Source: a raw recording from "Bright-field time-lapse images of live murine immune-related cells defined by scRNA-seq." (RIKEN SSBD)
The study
Single live mouse cells were filmed without labels, then isolated by an automated cell picker and profiled by single-cell RNA sequencing, which gave each cell its type. One set covers three cell lines (T cell, leukemia, hematopoietic progenitor), the other primary blood mononuclear cells (CD4+ T, CD8+ T and B cells).

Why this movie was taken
It is one of many single-cell recordings in a collection pairing live images with sequencing-defined type; it was not chosen for an event. This cell was typed as the T cell line; the lines were apparently imaged as a mixture (inferred from the file name). Greyscale bright field, Nikon Ti2-E, 20x objective, one focal plane; brightness is optical contrast and depends on focus, not a reporter. 30 frames, 1 min apart, 0 to 29 min. The field is 32 x 32 µm, enlarged 4x (0.08 µm per pixel as shown; original 0.32 µm), so fine detail is limited. Contrast is fixed; no frames were dropped or averaged. The crop appears re-centred on the cell in each frame, so travel cannot be read. No treatment or control is recorded; medium, temperature and substrate are unknown.

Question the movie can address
What do the cell's outline, size and internal texture look like, and do they change, and if so how, over 29 minutes?

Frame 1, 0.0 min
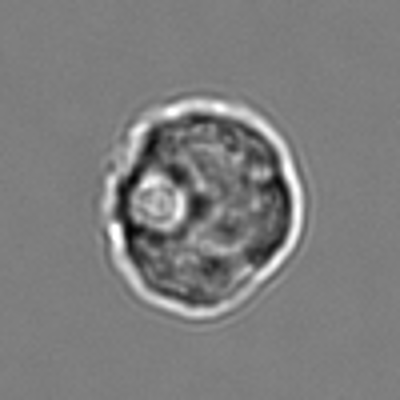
This is a single mouse T-lineage cell, typed by its RNA after filming. In such cells a large nucleus usually fills most of the volume, with mitochondria and vesicles packed into the thin cytoplasm around it. Beneath the membrane, an actin-myosin cortex holds the cell round by tension against internal pressure, and local actin assembly or cortical weakening pushes out ruffles or blebs. With no stimulus recorded, the movie probes how steady shape, size and internal organisation are over half an hour. Contrast comes from refraction, so no molecule is reported directly.

The cell is now rounded and unpolarised, with a continuous boundary and no uropod or broad lamellipod, which suggests that it is weakly attached and that its membrane is intact. It is about 15 to 17 µm across, well above a resting primary T cell (roughly 5 to 8 µm) and plausible for a growing line. On one side the edge is uneven, with a faint small protrusion that may be a ruffle or bleb. Just inside that side sits a sharply bounded round body about 4 µm wide, probably a fluid-filled vacuole or macropinosome, though engulfed material or an overlapping bleb is possible. The remaining interior is granular, and the nuclear border cannot be traced with confidence. No condensed chromosomes or cleavage furrow are evident.

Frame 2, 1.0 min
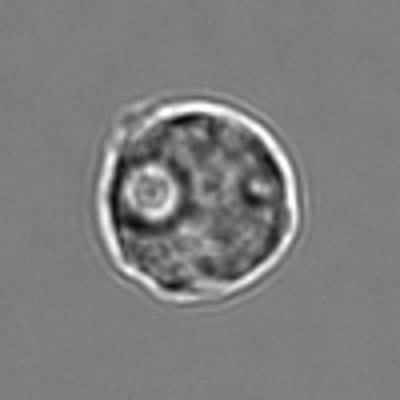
The cortex is remodelling within a minute while the cell stays rounded and intact. The long axis shortens from about 17 to 16 µm, making the outline more nearly circular. The uneven edge beside the round body has smoothed, and a faint thin fold now sits farther along the same side, with a shallow indentation elsewhere. The cell may have withdrawn one ruffle or bleb and raised another through local actin turnover and contraction. Alternatively, it may have turned slightly: the round body and the granules opposite shift in the same rotational sense, as does the fold. A single optical plane cannot separate these, nor turn the smaller outline into volume loss.

The round body keeps its roughly 4 µm width as the edge beside it changes, which slightly favours an internal vacuole or engulfed body over a transient overlapping bleb. The finer cytoplasmic texture rearranges, probably through organelle movement together with small focus or orientation changes.

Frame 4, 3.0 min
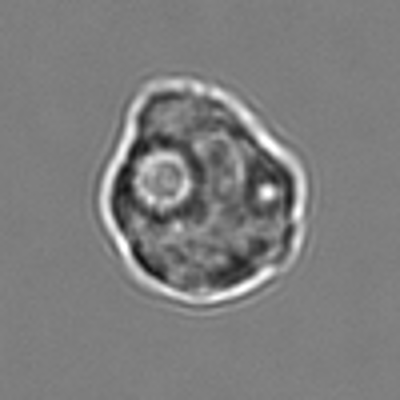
The cell is breaking its round symmetry by pushing out one broad protrusion. The faint fold seen at 1.0 min becomes a low bulge with a weak edge by 2.0 min. By 3.0 min it is a blunt lobe with a firm outline and slightly concave shoulders, lengthening the cell from about 16 to nearly 18 µm. A turn alone could not lengthen the cell, so the protrusion is real. A slight turn probably accompanies it: the round body and the interior texture move about 15° around the cell, and the protruding site moves about 30° in the same sense. The lobe's smoother interior suggests that cytosol entered ahead of most organelles, probably where the cortex weakened and contraction elsewhere drove flow into it. Its breadth and growth over two minutes would also fit actin-driven extension, and one lobe does not establish polarity or migration.

The round body stays inside, shifted only about 1 µm, which further argues against a bleb. Its apparent slight widening could be focus. A curved boundary beside it may be part of the nuclear envelope or a membrane fold. On the opposite side, a compact refractile granule is now sharp, probably having moved into focus.

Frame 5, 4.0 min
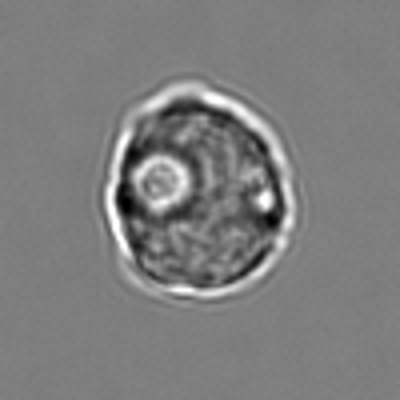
The cell is reabsorbing most of the lobe it pushed out by 3.0 min and returning to a rounder form. The lobe's blunt, shouldered outline collapses to a low cap with a softer edge, and the flank opposite the round body draws in. The cell shortens from about 18 to 17 µm and narrows from about 16 to 15 µm. The cortex probably reassembled beneath the lobe and myosin pulled it back, although lost actin support would look similar. Reversal this quick argues against stable polarity. Two minutes of growth is slow for a classical bleb, which in other cells expands in under a minute. The smaller outline could mean a taller cell rather than lost volume.

Granular cytoplasm now reaches the lobe's base, where the interior had been smooth. The round body keeps its position and roughly 4 µm width, consistent with an internal compartment, and the refractile granule lies closer to the cortex as that flank moves in. The curved boundary beside the round body has not kept its shape, weakening its reading as nuclear envelope.

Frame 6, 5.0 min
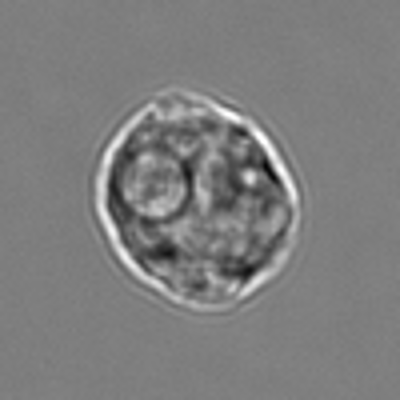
The cell's rounding does not hold: it spreads again to about 16.5 by 18 µm, from 15 by 17 µm. Such a quick rebound makes the contraction at 4.0 min more likely a change in height or focus than lasting volume loss. At the old lobe site, a thin-edged cap remains over a faint inner band, perhaps membrane lifted off cortex or a fold seen edge-on. A low, weakly edged bulge has appeared near the opposite end, so the cortex probably yields at several sites without a stable front.

The round body keeps its place but loses its strong rim, shows a mottled interior and looks about 5.5 µm wide. This is probably a focal change, since the cell edge also thins, so swelling cannot be claimed. The mottling weakens the clear-vacuole reading and leaves engulfed material more plausible, although overlying cytoplasm could add texture. The refractile granule now lies about 2 µm from its earlier position and farther from the cortex, through transport, cytoplasmic flow or cell tilt.

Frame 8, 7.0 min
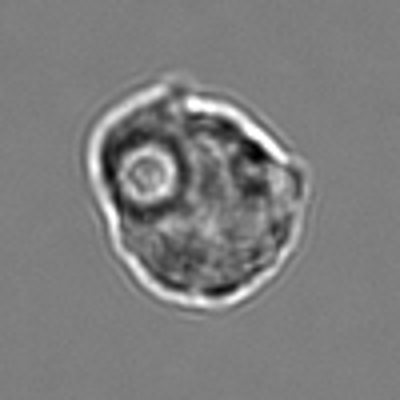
The cell spreads to a larger projected area, about a tenth more than at 5.0 min and about 17.5 by 18.5 µm at 7.0 min, while moving its protrusive activity to new sites, which argues further against a stable front. The larger outline could mean flattening as well as protrusion, so a volume gain cannot be claimed. By 6.0 min the old lobe site is a smooth arc, while a shouldered bulge rises beside the round body and a small cap appears on the flank near the refractile granule. By 7.0 min the first has broadened into a lobe above a shallow waist, and the cap persists with a weak edge. Cortical tension probably falls locally at both sites while contraction elsewhere supplies cytosol, although actin assembly could also extend them. The break in the rim near the old lobe, with a faint nub outside it, is probably a small bleb or fold; the cell shows no collapse suggesting rupture.

The round body sits at the new lobe's base. It reads about 5.2 µm wide at 6.0 min and 4.6 µm at 7.0 min, when its rim brightens and concentric rings appear; both changes probably reflect focal height, so they do not show a wall, contents or shrinkage. The granule fades, probably for the same reason.

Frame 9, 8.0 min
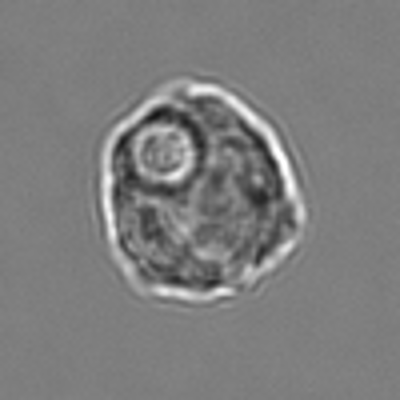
The cell appears to turn by roughly 25° while its cortex reshapes. The round body, the straight flank and the small cap beside it all swing in the same sense around the cell, keeping roughly their arrangement. A whole-cell roll, easy for a weakly attached cell, explains this better than separate transport of the body, although coupled flow of cortex and cytoplasm could look alike. Some apparent changes of protrusion site may therefore include turning.

Turning alone does not explain everything. The waist beneath the lobe is nearly gone, the cap is now a blunt corner, and the far flanks have flattened, narrowing the cell from about 17.5 to 16 µm. The cortex is probably pulling the lobe in under uneven tension. The rim break did not travel with the turn, so it is probably not one fixed bleb.

The round body stays near 4.5 to 5 µm wide, fitting a stable, roughly spherical inclusion; its contents remain unresolved.

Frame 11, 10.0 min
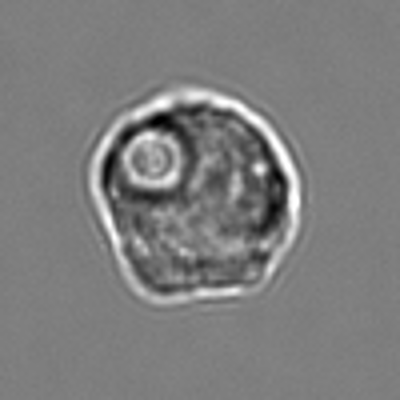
The cell withdraws one protrusion and redistributes its bulk, with little further turning. By 9.0 min the blunt corner has drawn out into a thin-edged cap about 2 µm high, separated from the cell body by an inner band. The band may be cortex left behind as membrane lifted off in a bleb, although a ruffle seen edge-on would look similar. By 10.0 min the cap is gone and a shallow indentation marks that flank, probably because actin-myosin reassembled there and pulled the membrane in, or the ruffle folded back.

The half holding the round body is now broad and domed, while the opposite end narrows to a flattened base. Uneven cortical tension probably displaced cytoplasm, but one minute of this shape does not establish polarity. Overall size stays near 17 µm.

The round body, about 4.7 µm wide, keeps its place near the cortex, so the earlier turn has largely stopped. A refractile granule sharpens again near the cortex, consistent with the same granule returning to focus. The rim break has closed, further weakening any reading of membrane rupture.

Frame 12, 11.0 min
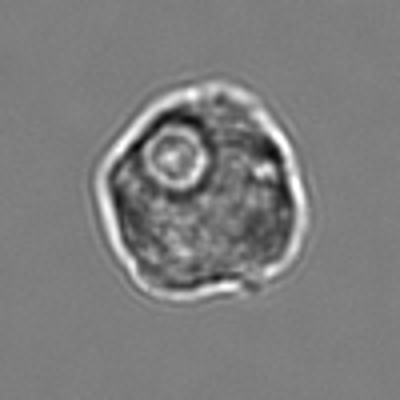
The cell loses the broad dome of a minute ago, which supports reading it as a passing distribution of bulk rather than polarity. The flank beside the round body flattens between a blunt corner and a low, weak-edged crown. The indented flank opposite fills out into a rounded bulge. Overall size stays near 17 µm, so contraction on the flattened side probably displaced cytoplasm into areas where the cortex was yielding. Faint curved bands beneath the crown may be a starting bleb or membrane folds.

The round body, still about 5 µm wide, moves roughly 1.5 to 2 µm away from its corner while the refractile granule stays almost in place. A simple in-plane turn would have carried both, so the inward-moving flank or local cytoplasmic flow probably pushed the body, although an out-of-plane roll could contribute. The granule now looks double, perhaps because a second one entered focus. A small notch interrupts the flattened base, probably a fold or tiny bleb, with no collapse to suggest rupture.

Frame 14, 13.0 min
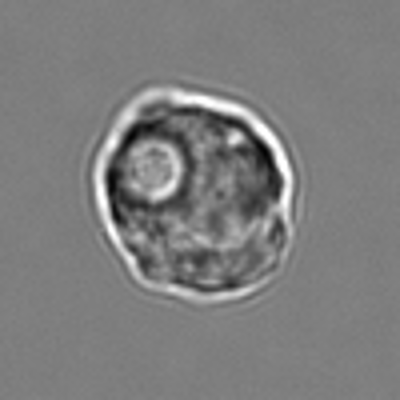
The cell turns, in the opposite sense to its turn at 8.0 min, while its cortex opens at a new site. At the notch seen at 11.0 min, a small, thin-edged cap emerges by 12.0 min and becomes a broader, low bulge by 13.0 min, supporting the notch as an early bleb rather than a simple fold. A pale arc now lies inside the bulge. It may be cortex left behind as membrane lifted away, although a nuclear edge or a membrane fold could look alike. Pressure probably drives fluid into the opening, but actin-led ruffling cannot be excluded.

From 12.0 to 13.0 min, the round body, the interior texture and the bulge all swing about 30° in the same sense, and the refractile granule about 50°. The body and granule stay about 7 to 8 µm apart, which favours a whole-cell turn over separate transport. A reversed turn suggests rocking about a weak attachment more than rolling steadily along. The dome over the body flattens over the same minute.

The round body is about 4.8 to 4.9 µm wide. At 12.0 min its ring is as sharp as at 1.0 min yet about half a micrometre wider, so it may be slowly enlarging. Its bright centre vanishes, so that feature was probably optical, not a fixed content.

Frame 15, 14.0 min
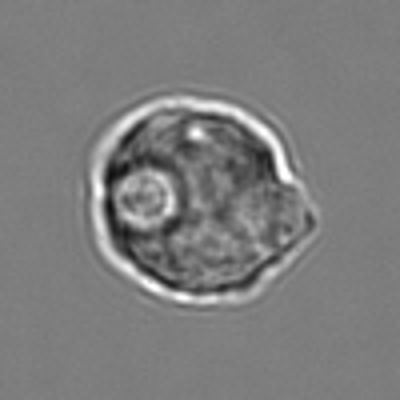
The cell pushes its new bulge out into a distinct protrusion and turns by about 30°. The low bulge of 13.0 min now extends roughly 2 to 3 µm beyond the rounded body, from a broad base with a sharp, concave shoulder on one side. It tapers to a thin-edged tip, and the cell's longest dimension reaches about 18 µm. The rest of the outline becomes smoother and rounder, so cortical tension there probably drove cytoplasm into the yielding site. The angular tip is less typical of a simple pressure-driven bleb, which is usually rounded, so actin pushing or a brief attachment may contribute.

The pale arc is no longer distinct, and granular cytoplasm reaches into the protrusion. A residual cortex that opened or broke down would fit, but so would a membrane fold leaving focus. The round body, refractile granule and protrusion shift in the same sense, with body and granule still 6.5 to 7 µm apart, again supporting a whole-cell turn. The body stays about 4.6 µm wide. One protrusion does not yet establish polarity.

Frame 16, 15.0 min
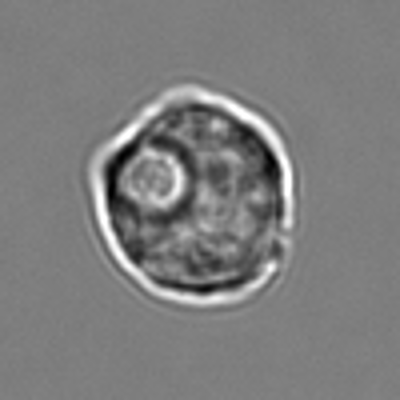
The cell pulls in nearly all of its angular protrusion within a minute, so this was another passing extension rather than a lasting leading edge. Its longest dimension falls from about 18.5 to 17 µm, and only a short break in the rim with a small, weakly edged nub remains near the old site. Myosin contraction of a rebuilt cortex probably retracted it, although loss of actin support or detachment of a brief attachment would look similar. The break is probably a fold or leftover bleb neck, since the cell shows no collapse or loss of granular contents.

The flank beside the round body flattens between a blunt corner and a soft-edged crown, much as at 11.0 min; cytoplasm displaced by retraction may be filling these yielding sites. The cell also reverses its turn: the body, the dimmer granule and the protrusion remnant all swing back by about 20°, undoing much of the last minute's rotation, with body and granule still near 6.7 µm apart. A reversal coinciding with retraction fits a cell rocking about a weak attachment, perhaps recoiling as the protrusion let go, better than one rolling steadily. The body is about 5 µm wide.

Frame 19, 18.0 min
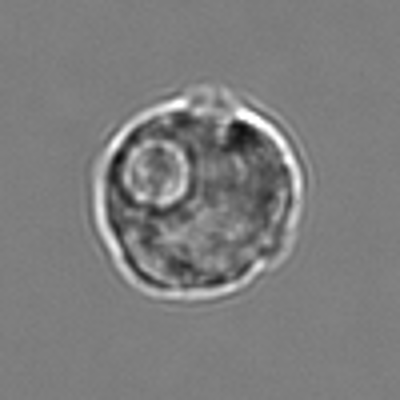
The cell draws in the bulge beside the round body, then yields at another site. By 16.0 min the blunt corner there has become a shouldered lobe. It flattens by 17.0 min, and by 18.0 min that flank is smooth and the cell nearly circular, about 16.5 µm across. Cortical tension probably recovered and pushed cytoplasm elsewhere. A small, weak-edged cap about 4 µm wide has meanwhile risen from the angular crown of 17.0 min, where the strong rim is interrupted. This is probably a bleb or ruffle over weakened cortex. Near the old angular protrusion, a low bulge with an inner band persists, so that site may still be weak.

The round body stays at the base of the bulge, separated from its edge by cytoplasm, and moves less than 0.5 µm per minute as the bulge grows and shrinks. The lobe is therefore cortex and cytoplasm pushing out past the inclusion, not the inclusion pressing on the surface. The body's bearing holds steady, so the turning has largely stopped, while the granule drifts a further 10 to 15° around the cell, probably by transport or local flow. A bright streak beside the new cap at 18.0 min may be that granule or a membrane fold.

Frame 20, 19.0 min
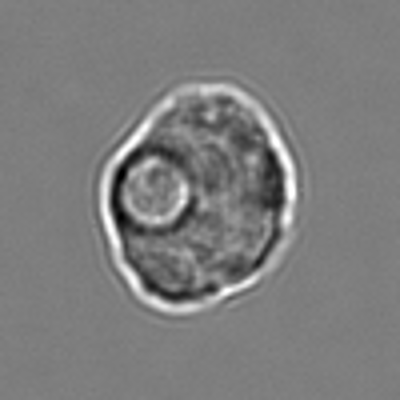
The cell turns its small cap into a broad lobe and lengthens along that axis, from about 16.5 to 18 µm, while narrowing to about 15.5 µm. The cap's weak edge is now a firm, continuous rim, and granular cytoplasm fills the lobe. Cortex probably yielded there, inward pull on the flanks drove cytoplasm in, and a new cortex formed beneath the membrane. Actin-driven widening is also possible. The straight to slightly concave flank between the lobe and the round body fits local tension. One minute of elongation still does not establish polarity.

Turning cannot produce the elongation, but a turn of up to about 20° may accompany it: the round body moves about 1 µm away from the lobe around the cell, and the outline fits best with a similar rotation. The rest of the interior supports this only weakly, and no other landmark can be followed securely, so local displacement of the body by cytoplasm entering the lobe is also possible. The body is about 5.4 µm wide and stays circular as the cell deforms, consistent with a fairly stiff or tense inclusion. The low bulge near the old angular protrusion flattens, though its rim remains weak. The refractile granule can no longer be identified confidently.

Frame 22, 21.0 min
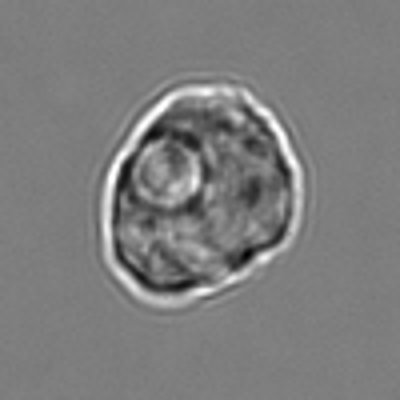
The cell takes in its broad lobe within a minute, then rebuilds a smaller, flatter crown there, so the elongation at 19.0 min was not the start of stable polarity. By 20.0 min the lobe is a rounded arc and the long axis has dropped from about 18 to 17 µm; by 21.0 min the cell is about 18 µm long again, but obliquely, from the crown to a blunt opposite end. The concave flank beside the round body fills out during retraction, probably as contracting cortex returns cytoplasm to it. A pale streak beneath the crown, where the rim weakens at 21.0 min, may be a membrane fold or residual cortex.

The weak rim near the old angular protrusion lifts into a small nub at 20.0 min and becomes a firm, rounded shoulder at 21.0 min, consistent with a small bleb gaining new cortex. A concave flank now separates it from the blunt end.

In the last minute the cell turns by about 15°: the round body, the rest of the interior, the outline and the shoulder all shift in the same sense. Much of the body's displacement, about 1 µm relative to the cell, comes from this turn. The body is about 5.2 to 5.4 µm wide, and its interior pattern changes each minute, probably with focus.

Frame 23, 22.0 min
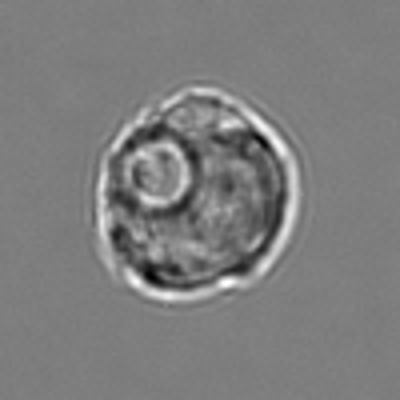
The cell smooths its far side while its crown stays active, shortening from about 18 to 17 µm. The angular shoulder across from the round body merges into an even curve and the concave flank beside it fills to a small notch, probably as cortical tension evens out and cytoplasm flows in. The flat crown becomes a blunt, peaked cap with a thin edge, partly marked off by a dark band and filled with finely granular material. This may be a low bleb over residual cortex, or a ruffle. The rim also weakens on the side of the cap nearer the round body and on the flank beyond that body, so yielding remains dispersed.

The round body shifts less than 1 µm and keeps its bearing, so the turn of the previous minute has stopped; it is about 5.3 µm wide. Its sharper ring probably reflects focus. Beside it, a partial arc encloses a finely textured region, a tentative candidate for the nucleus, though a membrane fold could look alike.

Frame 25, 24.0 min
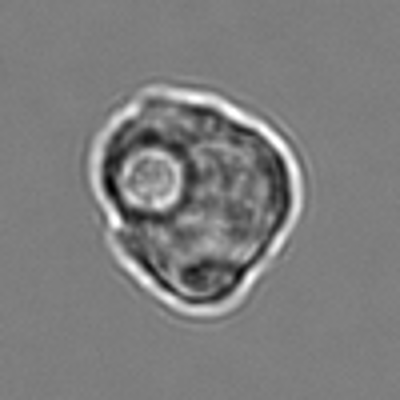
The cell shifts its main protrusion to the end roughly opposite the crown, again without keeping a stable front. By 23.0 min the peaked crown sinks to a low arc and the cell rounds to about 16.5 by 17 µm, with a faint nub outside the weak rim near the round body. By 24.0 min that area carries a firm, stepped shoulder, consistent with a small bleb gaining cortex. The opposite end has meanwhile become a blunt, tapered lobe with straight flanks, lengthening the cell to about 18 µm. Flank contraction probably drove cytoplasm there, though actin could have pushed. A dark band inside the lobe may be residual cortex or a fold. A sharp step in the rim between the round body and the lobe is probably where neighbouring cortical regions bulge unequally; no collapse suggests rupture.

The cell's contents rock as this happens. The body and the rest of the interior turn about 10° one way by 23.0 min, then about 23° back by 24.0 min, moving the body about 1.5 µm away from the old crown. The outline does not clearly follow the second turn, so the contents may have rotated beneath the cortex, or remodelling may hide a whole-cell turn. The body is about 5.1 to 5.3 µm wide. A thin arc beside it modestly supports the candidate nucleus, although it was indistinct at 23.0 min.

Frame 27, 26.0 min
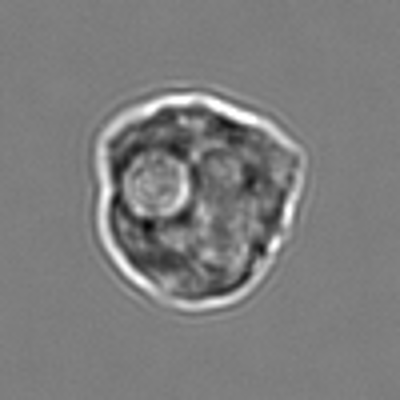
The cell withdraws the tapered lobe of 24.0 min within a minute, then yields at several other sites, so the lobe did not become a stable front. By 25.0 min that end is a blunt arc and the long axis has shortened from about 18 to 17.5 µm. A compact crown has risen at the opposite end, with a faint nub in a rim break beside the round body. By 26.0 min the crown is lower and broader, and the rim near the nub has become a firm corner, consistent with a bleb gaining cortex. A low bulge on the far flank sharpens into a thin-edged point, which could be actin-driven or a brief attachment. The cell is now about 17 µm across, so cytoplasm was probably redistributed.

The sharp rim step smooths out, fitting unequal bulging rather than damage. The round body shifts by under 1 µm; its slight apparent widening is probably focus. The adjacent arc changes from a broad boundary to a tight curve about 3 to 4 µm wide, weakening its nuclear reading.

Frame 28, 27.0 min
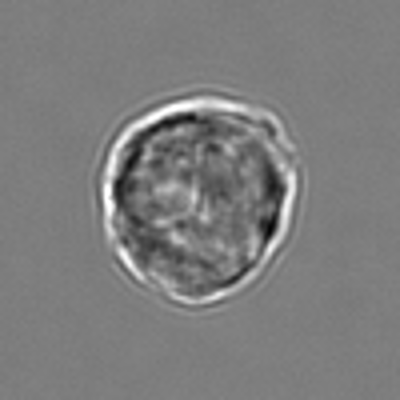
The cell rounds up within a minute, drawing in its crown, corner and thin-edged point. It narrows from about 17 to 15.5 µm and shortens slightly, leaving a projected area about a tenth smaller than at 26.0 min. Cortical tension probably rose around much of the cell, although it may instead have become taller, so volume loss cannot be claimed. Near the former point, a low, thin-edged cap lies outside a curved inner band. This fits membrane lifting off residual cortex in a small bleb, or a ruffle folding back.

The round body loses its sharp ring for the first time, leaving partial arcs near its former inner and lower borders. It probably lies above or below the focal plane, because the cell rolled, contracted or moved slightly in height. The dark band just inside the cell edge and the interior contrast also weaken, as they did at 5.0 min, so a height change of the whole cell probably contributes. At 5.0 min, however, the body's border stayed complete, so the body itself has probably moved within the cell too. Collapse of the body or release of its contents would look similar, and one frame cannot exclude either.

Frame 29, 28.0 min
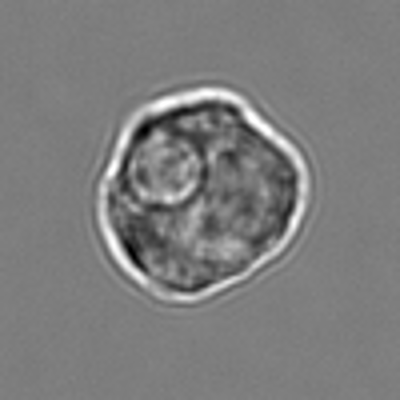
The round body is intact: it returns as a complete ring beside the cortex, about 5 to 5.5 µm wide. This rules against the collapse or release of contents left open at 27.0 min and supports its having passed briefly out of the focal plane. It now lies about 2 µm from where the partial arcs placed it, probably through cell roll or cytoplasmic flow. Its mottled interior leaves engulfed material plausible, but overlying cytoplasm could look the same.

The cell also gives up its rounded form, widening from about 15.5 to 16.5 µm while its length stays near 17 µm. The thin-edged cap and its inner band are gone, replaced by a firm, nearly straight flank between two blunt bulges, and the flank opposite the round body flattens as well. The cortex probably reassembled beneath the cap and pulled in, pushing cytoplasm toward the bulges, although a folding ruffle plus roll remains possible. A small rim step persists beside the body, without signs of rupture or lasting polarity.

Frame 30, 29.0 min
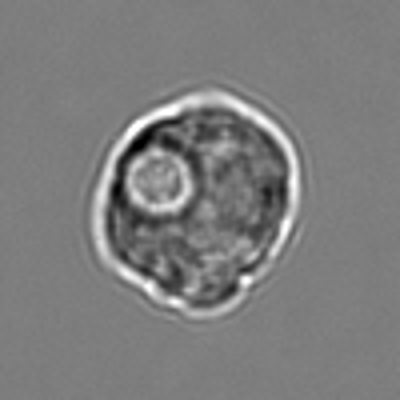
The cell's cortex yields again, at the end away from the round body. The blunt bulge there becomes a thin-edged lobe about 6 µm wide but less than 2 µm high, set off by two notches, lengthening the cell from about 17 to 18 µm. The notches suit membrane bulging through a gap in tense cortex, although the lobe's base is hardly narrower than the rest and a ruffle is possible; granular material inside means it holds more than clear cytosol. A low peak with a weak rim forms at the opposite end, while the flattened flank beside it and the rim step near the round body smooth out.

The round body barely moves, by about 0.5 µm. Its brighter ring and more even interior probably reflect focal height, so its contents remain unresolved. Focus does not easily explain its size: with the ring equally sharp, it was about 4.3 µm wide at 1.0 min, 4.8 µm at 12.0 min and is now 5.3 µm, so it has probably swollen slowly. Fluid entry or fusion with smaller vesicles could do this.

Over 29 minutes, the cell shows continual, reversible cortical remodelling, without lasting polarity, division, rupture or sustained size change. The round body persists and probably enlarges, but the nucleus was never identified securely.

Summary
This T-lineage cell stays rounded while its surface is continually remodelled. Its actin-myosin cortex probably holds it under tension: where the cortex yields, cytoplasm pushes out, and rebuilt cortex draws the bulge back. Actin-driven ruffling could contribute, since neither actin nor myosin was labelled.

A broad lobe grew from 1 to 3 min and mostly retracted by 4 min. Bulges then appeared at other sites (6 to 9 min). A notch seen at 11 min became an angular protrusion by 14 min, nearly gone at 15 min. Lobes at 19 and 24 min each retracted within a minute, the cell looked smaller at 27 min, and a notched lobe formed at 29 min. Shared shifts of internal landmarks suggest that the cell rocks: it turned about 30° by 8 min, nearly 60° the other way from 12 to 14 min and about 20° back at 15 min, with smaller turns at 21 and 24 min.

A round inclusion persisted and probably swelled, from about 4.4 to 5.3 µm wide. It lost its ring at 27 min and regained it at 28 min, probably after leaving focus. No division, rupture or lasting polarity appeared.

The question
The movie answers clearly for outline, and partly for size and texture. The outline stays broadly round but changes almost every minute, with shallow lobes, caps and notches that come and go; 3 to 4, 14 to 15, 19 to 20 and 24 to 25 min show this best. A given shape is largely forgotten within two minutes. Projected size fluctuates between about 15 and 18 µm across, with no trend in area, but one focal plane cannot give volume. The texture is granular, with one prominent round inclusion (0, 7, 14, 22 and 29 min). Granules rearrange, but movement, cell turning and focus cannot be fully separated. The nucleus was never securely identified, and re-centring hides any migration.

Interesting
1. The round inclusion stays circular as the cell deforms and widens by about 20% while the cell does not, roughly a 1.7-fold volume gain if it is a sphere. Focus alters its apparent width, as at 5 to 6 min, but the widening remains when equally sharp rings are compared, so I am fairly confident that it swells. I am also fairly confident that it is internal, but unsure whether it is a vacuole, macropinosome or engulfed body. Macropinosomes in macrophages normally shrink within about 30 min (PMC9630563), so swelling would suggest fluid entry or fusion outpacing water loss. Z-stacks with membrane, lysosome and DNA dyes, plus dextran uptake, would test identity and growth.

2. Most large lobes retract within one to two minutes and the cortex yields again without settling on a front. Two other cells of the same line forget their outlines as quickly, so the inclusion is probably not the cause. I am confident about the reversals, less so about blebbing over ruffling: typical blebs expand in 10 to 30 s and retract over 1 to 2 min (PMC4632591), and one frame per minute cannot resolve the expansion. Faster imaging of labelled actin and membrane, with myosin or Arp2/3 inhibition, could distinguish them; an adhesive or chemokine-bearing surface could test whether a front stabilises.

3. The inclusion, granule and surrounding texture swing together one way and then back between 12 and 15 min, and while visible the inclusion stays within an arc of about 55° throughout. This suggests a weakly attached cell rocking about a contact rather than rolling freely. I am moderately confident; coupled internal flow could look similar. Tracking surface beads and organelles in three dimensions would separate them.

